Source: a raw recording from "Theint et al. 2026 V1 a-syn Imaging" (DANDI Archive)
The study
Lewy body dementias involve alpha-synuclein aggregates in cortical neurons and impaired visual perception. Thy1-jRGECO1a mice were injected in primary visual cortex (V1) with alpha-synuclein pre-formed fibrils, which seed aggregates, or a control solution, and imaged awake through a cranial window over the following months.

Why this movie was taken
It is one of many recordings of spontaneous or visually evoked activity, and was not chosen for what it shows. Mouse 969, awake and head-fixed before a black screen, 3 months after injection; the file does not say which injection it got. Two-photon imaging of upper layers of V1. jRGECO1a, a red calcium indicator, brightens in neurons and their processes when they fire; it does not report aggregates. Left: fluorescence, fixed contrast. Right: same field, dF/F against each pixel's 30th percentile in this clip, smoothed, black 0% to white +60%; faint flickering grain is photon noise. Pixels 1.1 µm. The clip is 59.6 s, 150 frames, about 0.4 s apart, each averaging 4 raw frames (10 Hz), from raw frames 2051-2650 of 3000. Frames were rigidly aligned; motion in depth remains and bleaching is uncorrected. The view may be rotated or mirrored.

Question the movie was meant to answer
Without a visual stimulus, which neurons and processes show calcium rises, how often, and are the rises isolated or shared across the field?

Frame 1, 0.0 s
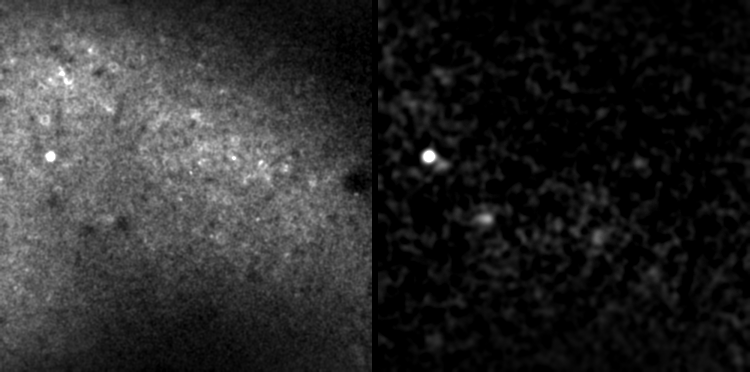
Layer 2/3 or nearby upper-layer V1 is a dense mesh of dendrites and axons with scattered cell bodies, most of them probably excitatory pyramidal cells, because Thy1 drives jRGECO1a mainly in such neurons. When a neuron spikes, voltage-gated channels admit calcium, which binds the indicator; pumps and buffers then clear it over a fraction of a second to seconds, so each transient blurs a spike or burst. Without a patterned stimulus, activity must come from recurrent cortical input, thalamus and arousal or movement signals. The recording asks whether that drive recruits cells singly or together, in cortex that may or may not have been seeded with alpha-synuclein.

At this moment the network is sparsely active. One compact, roughly soma-sized structure is far above its own baseline, so it is probably a neuron caught during or just after a burst; a weaker rise touching it could be its dendrite or a neighbour. A second small patch is modestly raised, while most of the tissue stays near baseline. Several bright spots and rings in the raw fluorescence show little dF/F, so they reflect steady indicator or resting signal rather than current firing. The dark round or elongated gaps are probably vessels or unlabelled cells. One frame cannot show how long the active cell's rise will last.

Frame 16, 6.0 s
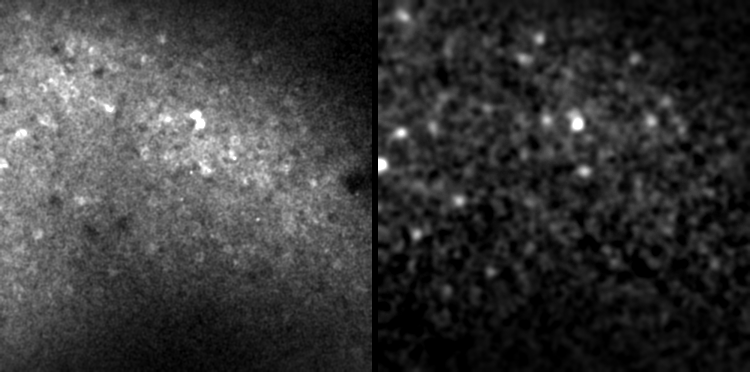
V1 shifts from single cells firing in turn to many cells active together. The neuron that was bright at the start loses about half its signal within 0.4 s, is only weakly raised at 0.8 s and is at baseline by 1.2 s, as expected when a brief burst ends. Over the next four seconds different cells rise, one or a few at a time, and the mesh is quietest at 1.2 and 2.4-2.8 s. By 6.0 s about ten soma-sized spots are raised at once, scattered rather than clustered, the strongest next to a steadily bright cell, and the mesh between them is about 6% above its usual level.

Ten at once is more than these cells would usually reach by firing independently, so the scattered co-activation suggests a shared input, probably recurrent cortical drive or an arousal or movement signal. Tiny bright puncta keep their usual brightness, so a shift in depth is unlikely to have created it. One resting-bright cell from the first frame did rise at 3.2 s, so steady brightness there did not mean a permanently silent cell.

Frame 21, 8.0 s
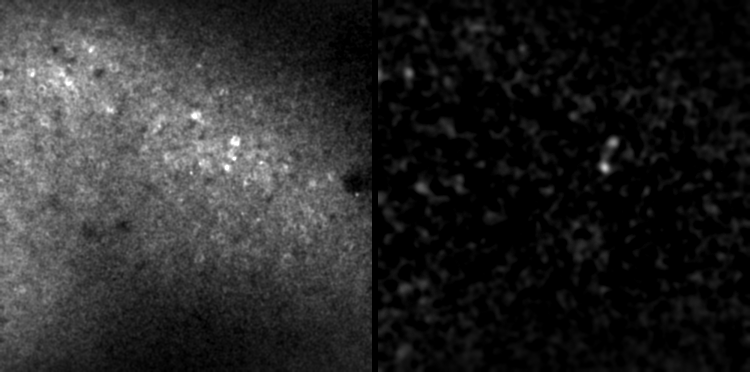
V1 ends its group burst within 0.4 s, then fires in smaller, changing sets. About ten spots vanish almost together by 6.4 s, an ordinary end to brief bursts, because in the V1 of Thy1-jRGECO1a mice the signal halves in about 0.11-0.18 s (PMC6181368), less than the gap between frames. A different, weaker set then appears, and one ring-shaped cell is raised at 6.4 s, weaker at 6.8 s, up again at 7.2 s and dim by 7.6 s. It probably fired twice, since the tiny bright puncta stay steady and give no sign of a change in depth. At 7.2 s the mesh rises more than before, with several cells including the neuron that led at 0.0 s, so shared drive is the likelier cause.

At 7.6 s two cells roughly 30 µm apart brighten together, with a third body raised between them, then fade but stay raised at 8.0 s while the field falls near baseline. Their local, graded decline fits calcium clearing after firing, probably in neighbouring neurons sharing input.

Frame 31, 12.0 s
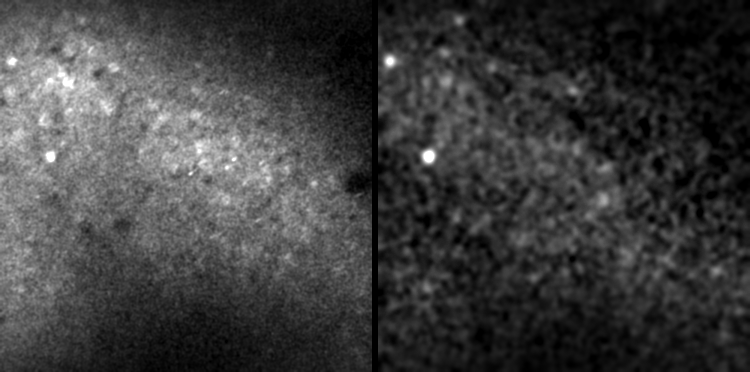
V1 passes activity among different neurons, then two cells about 110 µm apart fire together twice. At 8.8 s one soma-sized cell is strongly raised, with a second beside the large dark gap far across the field. The first is weaker at 9.2 s and near baseline by 10.0 s, a graded fall that fits calcium clearance after a burst, while a resting-bright neighbour rises briefly.

After a near-quiet field at 10.0 s, the two cells are up at 10.8 and 11.2 s, close to baseline at 11.6 s, and up together again at 12.0 s. One of them is the neuron that led at 0.0 s. Falling and returning as a pair suggests an input they share, though two coincidences are few. Weaker companions at 10.8 s are mostly gone by 11.2 s.

At 12.0 s the mesh rises about 9% across much of the field, while small bright structures are streaked and the puncta lose nearly a third of their brightness. The tissue therefore moved, but blur alone should not raise the average signal. The neuropil was probably activated too, perhaps by the same movement or by arousal.

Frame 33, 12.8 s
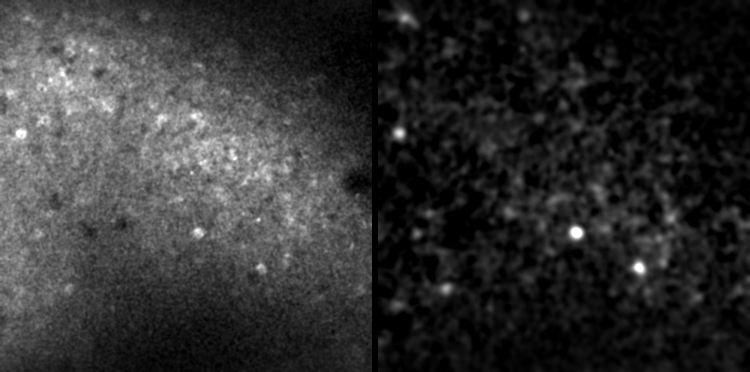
V1 passes its strongest activity from one pair of neurons to another. The two cells active together at 12.0 s are much weaker at 12.4 s and near baseline by 12.8 s, the pace expected of jRGECO1a once firing stops.

At 12.4 s many soma-sized spots are modestly raised, and most fade within 0.4 s. The tissue is still slightly blurred then, so this group is less certain than the one at 6.0 s. Two cells about 80 µm apart instead roughly double while the mesh falls back, and a third near the field edge stays raised. This continued growth against a quieting background favours real firing, probably recruited by shared local input. Puncta and dark gaps are sharper than at 12.0 s, so the tissue is settling and the size of their rise is uncertain.

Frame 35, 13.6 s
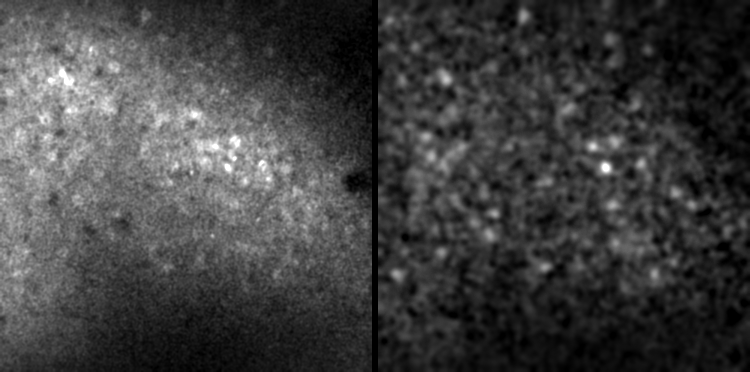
V1's strongest signal leaves the pair of cells that dominated at 12.8 s while the mesh climbs to about 10% above its usual level. The pair and the strong cell at the field edge keep roughly a third to a half of their rise at 13.2 s and are near baseline at 13.6 s. That stepwise fall fits calcium clearance as firing ends, and supports real bursts in those cells.

At 13.2 s the leading neuron is one on the side of the large dark gap, which jumps far above baseline and has lost most of its rise by 13.6 s, as a brief burst would. The next leader, in the central cluster of resting-bright cells, is already raised at 13.2 s and slightly stronger at 13.6 s, which fits continued spiking. Two weaker spots stay raised in both frames. Small structures blur again at 13.6 s and puncta dim by about a fifth, so the tissue moved, but blur does not explain a brighter mesh. Neuropil was probably driven together with many weakly raised cells, perhaps by arousal or movement.

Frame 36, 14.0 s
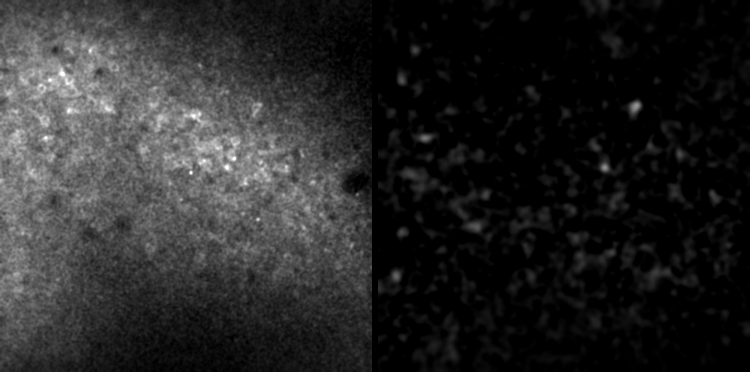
V1's activity falls back toward baseline almost everywhere, leaving a few isolated cells raised. The mesh, about 10% above its usual level at 13.6 s, is slightly below it by 14.0 s, and the scattered spots fall with it. Motion blur clears at the same time, so single cells and dark gaps look sharper, but sharpening should not lower the average signal. A sudden drop in shared drive to the neuropil is the likelier cause.

The leading cell of the central cluster holds its place and keeps nearly all its excess over the surrounding mesh, so it was probably still firing.

About 75 µm away, a ring-shaped cell becomes the strongest rise. The ring fits indicator in cytoplasm around a dim nucleus. The cell was already partly raised at 13.6 s, and the puncta are back at their usual brightness, so a burst is more likely than a cell drifting into focus.

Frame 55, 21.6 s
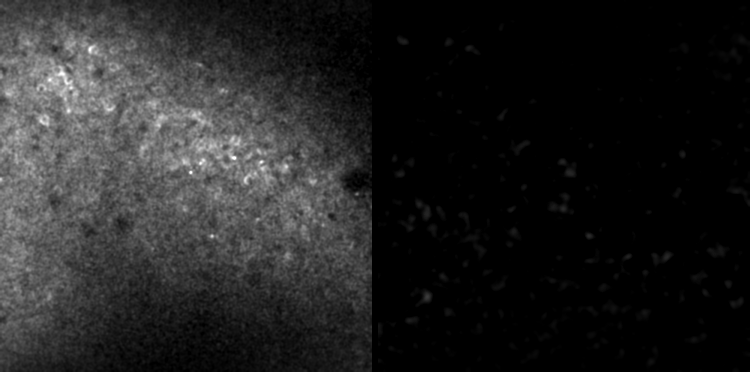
V1 first drops into its deepest silence so far, then passes through a broader active period and falls quiet again by 21.6 s. At 14.4-14.8 s no cell is raised and the mesh sinks to about 13% below its usual level. The tiny puncta keep their brightness, so neither illumination nor focus was lost. Synaptic drive and firing in the processes probably paused together. Activity is back by 15.6 s and dips again at 16.4 s.

From 18.0 s through 19.6 s the mesh is mostly slightly raised while different cells lead, which fits network drive, perhaps from arousal, reaching neuropil and a changing, scattered set of neurons. One central cell is raised from 17.6 to 18.4 s and again at 19.2 s, so it fired repeatedly. A cell near the field edge rises at 15.2 s and again at 19.2 s after dropping to baseline, probably two separate bursts.

At 20.4 s another neuron gives the strongest rise of this stretch, with a bright cytoplasmic ring. It was already rising at 20.0 s, has lost about two thirds by 20.8 s, and keeps a remnant at 21.2 s, a graded decline that fits calcium clearance. The mesh sinks with it to about 8% below its usual level.

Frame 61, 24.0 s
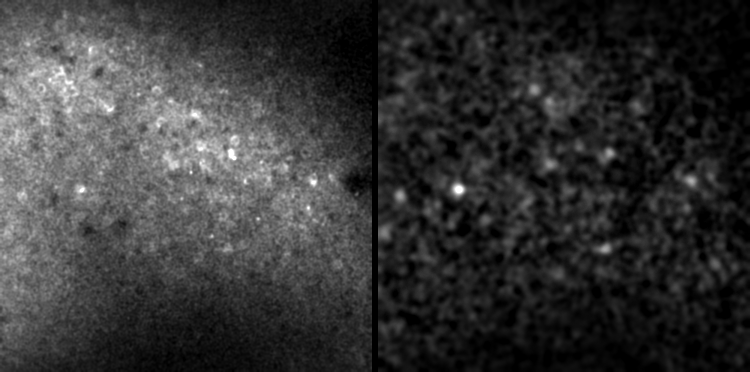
V1 climbs from near-quiet back toward a broadly active state, and one neuron then fires strongly. The mesh rises unevenly at first, in the lower-intensity half of the field at 22.0 s, and is most widely raised by 24.0 s. A cell close to the large dark gap rises at 22.8 s, weakens, and remains raised through 24.0 s. That persistence far outlasts the indicator's usual decay, so the cell probably keeps firing.

At 24.0 s the strongest cell goes from near baseline to far above it within 0.4 s, and its body stands out in the raw fluorescence. So abrupt a rise fits calcium entry during a spike burst. Several weaker, scattered cells rise with it, including a resting-bright cell in the central cluster, together with the mesh. Shared network drive, perhaps from arousal or movement, probably recruits them unequally. The small bright puncta keep their usual brightness from 21.6 s on, so the newly visible bodies are better explained by firing than by motion in depth.

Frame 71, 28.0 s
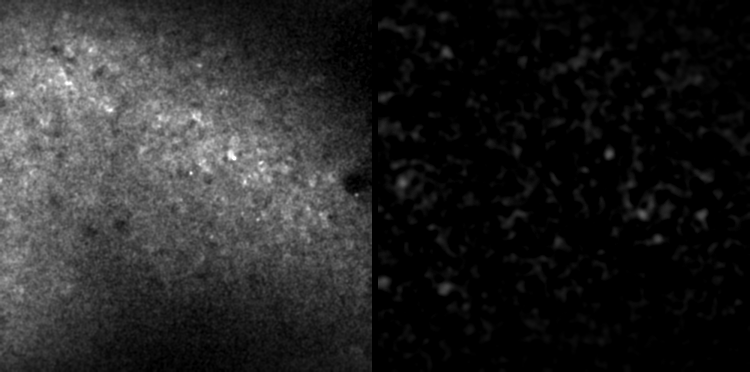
V1 breaks the broad rise at 24.0 s into bursts among a few separate cells and ends near-quiet. The cell that dominated at 24.0 s is clearly weaker at 24.4 s and faint by 24.8 s, a graded fall, while the resting-bright cell of the central cluster and the one near the large dark gap stay raised or strengthen.

At 24.8 s three cells well over 100 µm apart stand out against a quieter mesh, and all persist at 25.2 s, which supports real spiking. Two are weak by 26.0 s, but at 26.4 s all three are raised together again, one of them weakly. A second joint rise makes a shared input more plausible than chance overlap, although some neurons join only once.

At 26.8-27.2 s the mesh rises again by about 5-6%. The neuron that led at 0.0 s leads at 26.8 s and another at 27.2 s, each for one frame, as brief bursts would. The central cell, active in most frames since 24.0 s, is at baseline at 27.2 s and raised again at 28.0 s as the mesh falls quiet, so it probably fires in repeated bouts.

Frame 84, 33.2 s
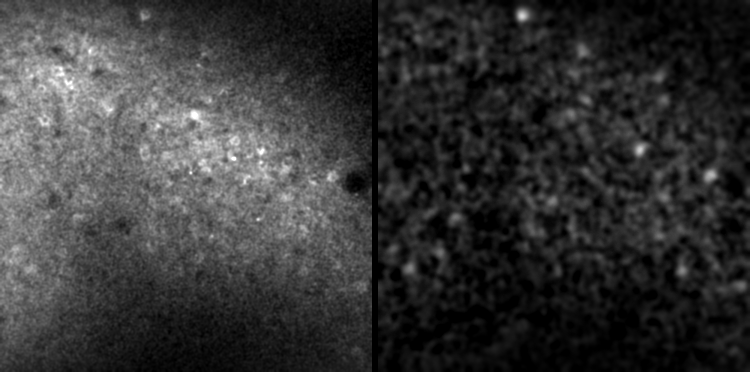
V1 moves from scattered single-cell firing into another broad rise, with different neurons leading each time. At 28.4 s the resting-bright central cell and its touching neighbour are raised together, then weaken. A cell near the large dark gap is strongest at 28.8 s, faint at the same place at 29.6 s, and gone by 30.4 s, a graded fall that fits calcium clearance after a burst. The neuron that led at 0.0 s dominates at 29.2 s and has half that rise at 29.6 s.

After a near-quiet moment at 30.4 s, several cells of the central cluster rise together at 31.6 s. By 32.4 s they have quietened and two adjacent cells in another resting-bright group lead, while an edge cell that was weak at 31.6 s grows stronger.

At 33.2 s those cells are down, and new ones, over 200 µm apart at the extremes, rise with the mesh, which probably reflects shared drive. Resting rings and tiny puncta hold steady from 29.6 s onward, so depth shifts are unlikely and firing by local groups in turn is well supported.

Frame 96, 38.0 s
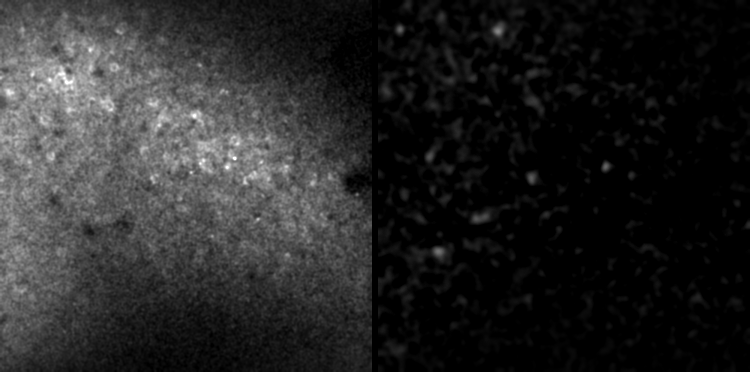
V1 falls from the broad rise at 33.2 s into sparse firing by 34.0 s, then the mesh rises again before returning to near-quiet at 38.0 s. The cell near the large dark gap stays raised from 33.2 through 34.0 s and is gone by 34.4 s, so it probably fired throughout and then stopped. Another neuron dominates at 34.0 s, falls, rises at 34.8 s and again at 35.6 s, and is down by 36.4 s. Three rises in two seconds at one place, with the puncta steady, indicate repeated bursts. A cell about 200 µm away builds from 34.8 to 35.2 s, holds at 35.6 s, weakens, and is raised again at 36.4-36.8 s, so it fires in two bouts.

By 37.2 s the mesh is about 5% up without a strong leading cell, which could reflect shared subthreshold or axonal drive to the neuropil. One resting-bright cell brightens modestly with the mesh at 33.2 and 36.4-37.2 s. Puncta do not dim at those moments, so the cell more likely shares the drive than moves in and out of focus.

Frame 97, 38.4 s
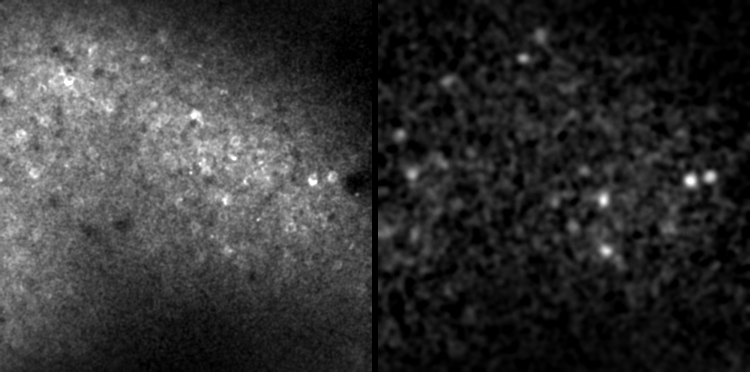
V1 jumps within 0.4 s from near-quiet to a scattered group of active cells, led by two neighbours about 22 µm apart beside the large dark gap. Two more cells rise strongly, roughly 100-120 µm from that pair, with weaker rises as far as the opposite side of the field, and the mesh gains about 8%. Spike-driven calcium entry can be this abrupt. The neighbours could share local input, while the spread would fit a wider drive such as arousal.

Depth motion is a weak alternative. Tiny puncta beside the active cells keep their usual brightness and resting structure is, if anything, clearer, so the pair's bodies, barely visible at 38.0 s, probably brighten because calcium rises in them. The few weak spots at 38.0 s are lost as the new set appears, which would fit one set of neurons falling silent as another fires. Chance overlap of a few bursts remains possible.

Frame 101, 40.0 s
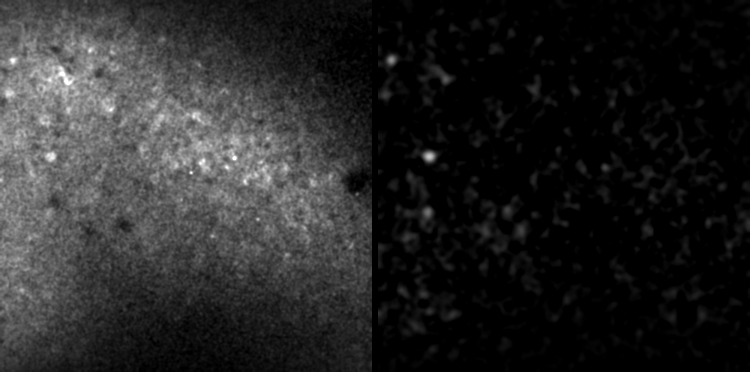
V1's scattered group of active cells breaks up within 0.8 s, and the field then falls to near-quiet with one neuron leading. At 38.8 s the pair beside the large dark gap splits: one cell brightens while its neighbour is mostly lost. Another cell over 100 µm away is still raised, and one far across the field grows. These different courses favour real, partly overlapping firing over a single passing artefact.

By 39.2 s two of these cells keep about a quarter to a third of their rise and the rest are near baseline. With a signal that halves in well under 0.4 s, that is the ordinary end of brief bursts. The group event was real firing, though whether a common input caused it is not shown.

The mesh stays close to its usual level at 39.2 and 39.6 s. By 40.0 s the neuron that led at 0.0 s rises abruptly against a quiet mesh. A cell about 110 µm away rises with it, more weakly. These are the two cells that rose together at 10.8-12.0 s, so they may share an input.

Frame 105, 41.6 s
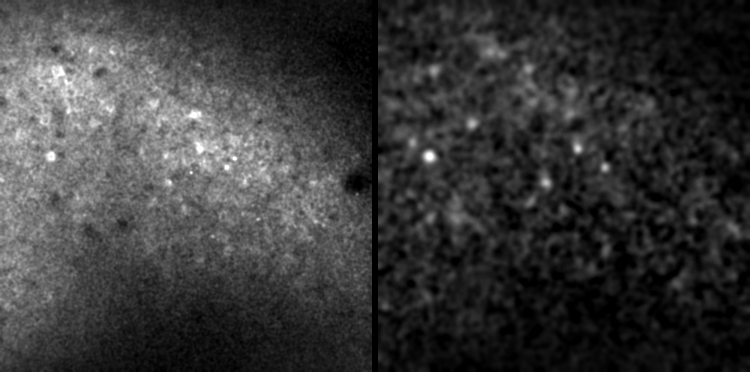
V1 moves from isolated bursts into a broader active period that strengthens to 41.6 s. The neuron that rose at 40.0 s is near baseline at 40.4 s, when another about 150 µm away jumps far above its baseline. This second cell is still raised, at about half, at 40.8 s and gone by 41.2 s. That graded fall in one place, against a quiet mesh, fits the tail of a burst.

The mesh then rises by about a tenth across much of the field within 0.4 s and stays up, with several scattered cells brightest at 41.6 s. Shared drive, perhaps from arousal, probably reaches neuropil and cells together. The 40.0 s neuron returns at 41.2 s and strengthens, as if firing again. The raw view at 40.8 s resembles that at 40.0 s, yet the cell is missing, which favours real bursts over a revisited depth. Tiny puncta also keep their usual brightness through 41.6 s, so motion in depth is unlikely to account for the shared rise.

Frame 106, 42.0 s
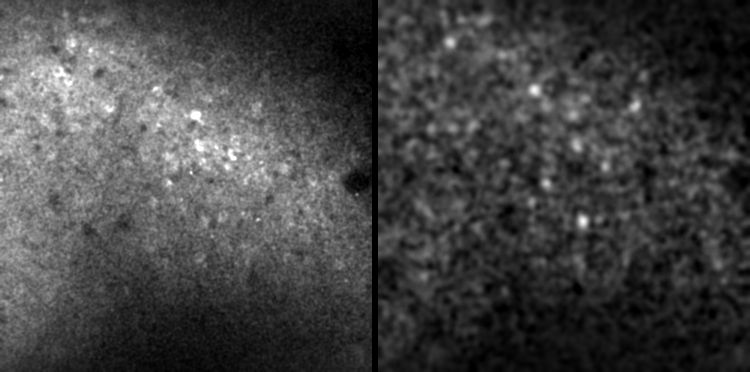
V1 stays broadly active as the mesh rises to about 11% above its usual level, but a different set of neurons now leads. The strongest cell at 41.6 s, on the side far from the large dark gap, loses most of its rise within 0.4 s. With an indicator that halves in well under 0.4 s, this is what the end of a burst should look like.

Two cells, about 155 µm apart, become the brightest, with weaker rises elsewhere. Their bodies emerge in the raw view while nearby puncta keep their brightness, so new spiking under shared drive is more likely than refocusing. Three central neurons within tens of micrometres of each other stay raised in place, barely weaker than at 41.6 s. That is too little change for clearance alone, so they probably keep firing. Mesh activation is therefore well supported here, though arousal or movement as its cause is a guess.

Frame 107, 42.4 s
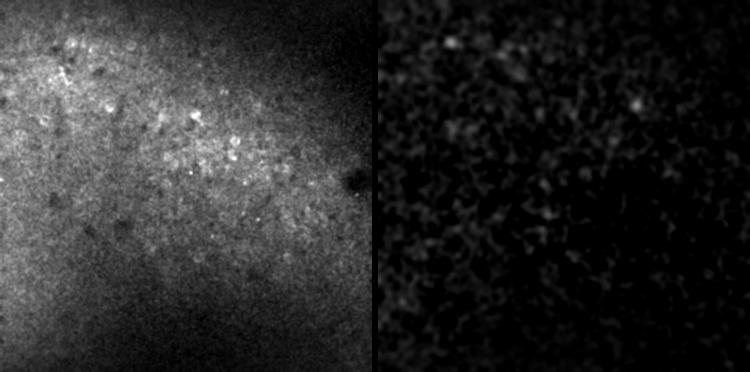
V1 drops from broad activity to near-quiet within 0.4 s, with two cells still clearly raised, about 215 µm apart. The two cells that led at 42.0 s lose nearly all their signal. The puncta are unchanged, so the plane probably did not move, and a rise confined to one frame fits a single brief burst in each cell.

The mesh falls almost everywhere at the same time, from about 11% above its usual level to slightly below it. Shared drive has probably ended, since neither lost focus nor lost illumination would spare the puncta. The three central neurons that held their signal at 42.0 s now keep half of it at most, as expected when firing stops.

The two persistent cells stay raised in place, one of them slightly stronger against its surroundings than before. They probably go on firing after the shared drive ends, so not every neuron follows it.

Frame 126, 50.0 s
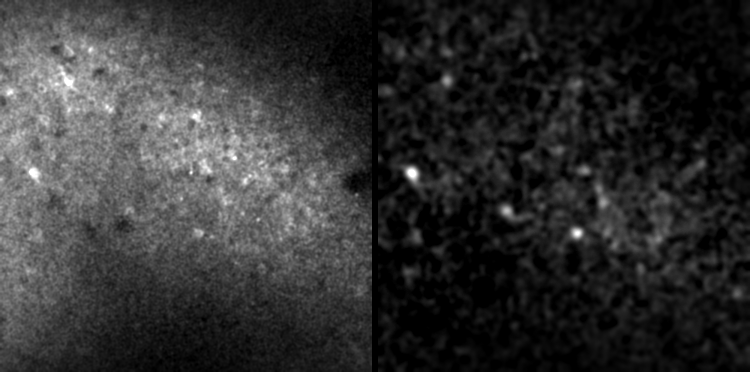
V1 alternates between broad, weak activity and sparse firing, then ends with three well-separated cells active. The mesh and scattered cells are raised at 43.6 s, with the strongest cell near the field edge beyond the large dark gap. By 44.8 s the field is near-quiet except for two cells about 18 µm apart. At 45.6 s several separate neurons rise, and one of them stays strong through 46.0 s in an otherwise silent field and is weaker at 46.4 s, an isolated bout of firing.

At 47.6 s two central-cluster neurons about 30 µm apart rise. One has a resting ring already visible at 42.4 s, when it was near baseline, so refocusing poorly explains its rise. Both remain weakly raised in place at 48.8 s against a quiet mesh, which outlasts simple clearance and suggests some continued firing, perhaps driven by shared local input.

At 49.2 s the mesh sinks to about 8% below its usual level. By 50.0 s three other cells, roughly 80 to 190 µm apart, lead while the mesh rises patchily, so shared drive could have recruited them. One of the three also led at 12.8 s.

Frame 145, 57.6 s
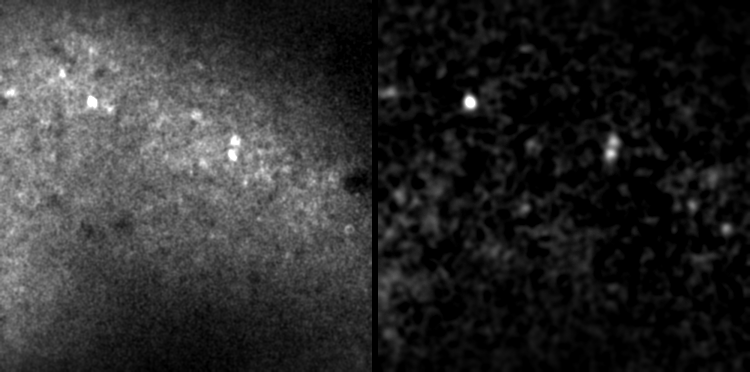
V1 stays mostly in sparse, local firing, with a different small group of neurons leading each time. The three cells that led at 50.0 s are down by 51.2 s, while a central, resting-bright cell that was weakly raised has strengthened. At 52.4 s two neighbours about 24 µm apart are raised in an otherwise almost silent field. Both had begun to rise at 52.0 s and are still weakly raised at 52.8 s, which fits bursts driven by shared local input, with no field-wide drive needed.

At 55.2-55.6 s the mesh rises in the half toward the large dark gap, perhaps from axonal or subthreshold input, while one cell in the opposite half brightens strongly at 55.6 s. By 56.4 s several cells rise on that opposite side. Among them are the two neurons, about 110 µm apart, that rose together at 10.8-12.0 s and at 40.0 s, which strengthens the case that they share an input.

At 57.6 s that group is largely down; one neuron and a closely apposed pair about 165 µm away brighten strongly, probably during bursts. Puncta dim by about a fifth and several structures blur at 57.2-57.6 s, so the tissue moved and the size of these rises is uncertain.

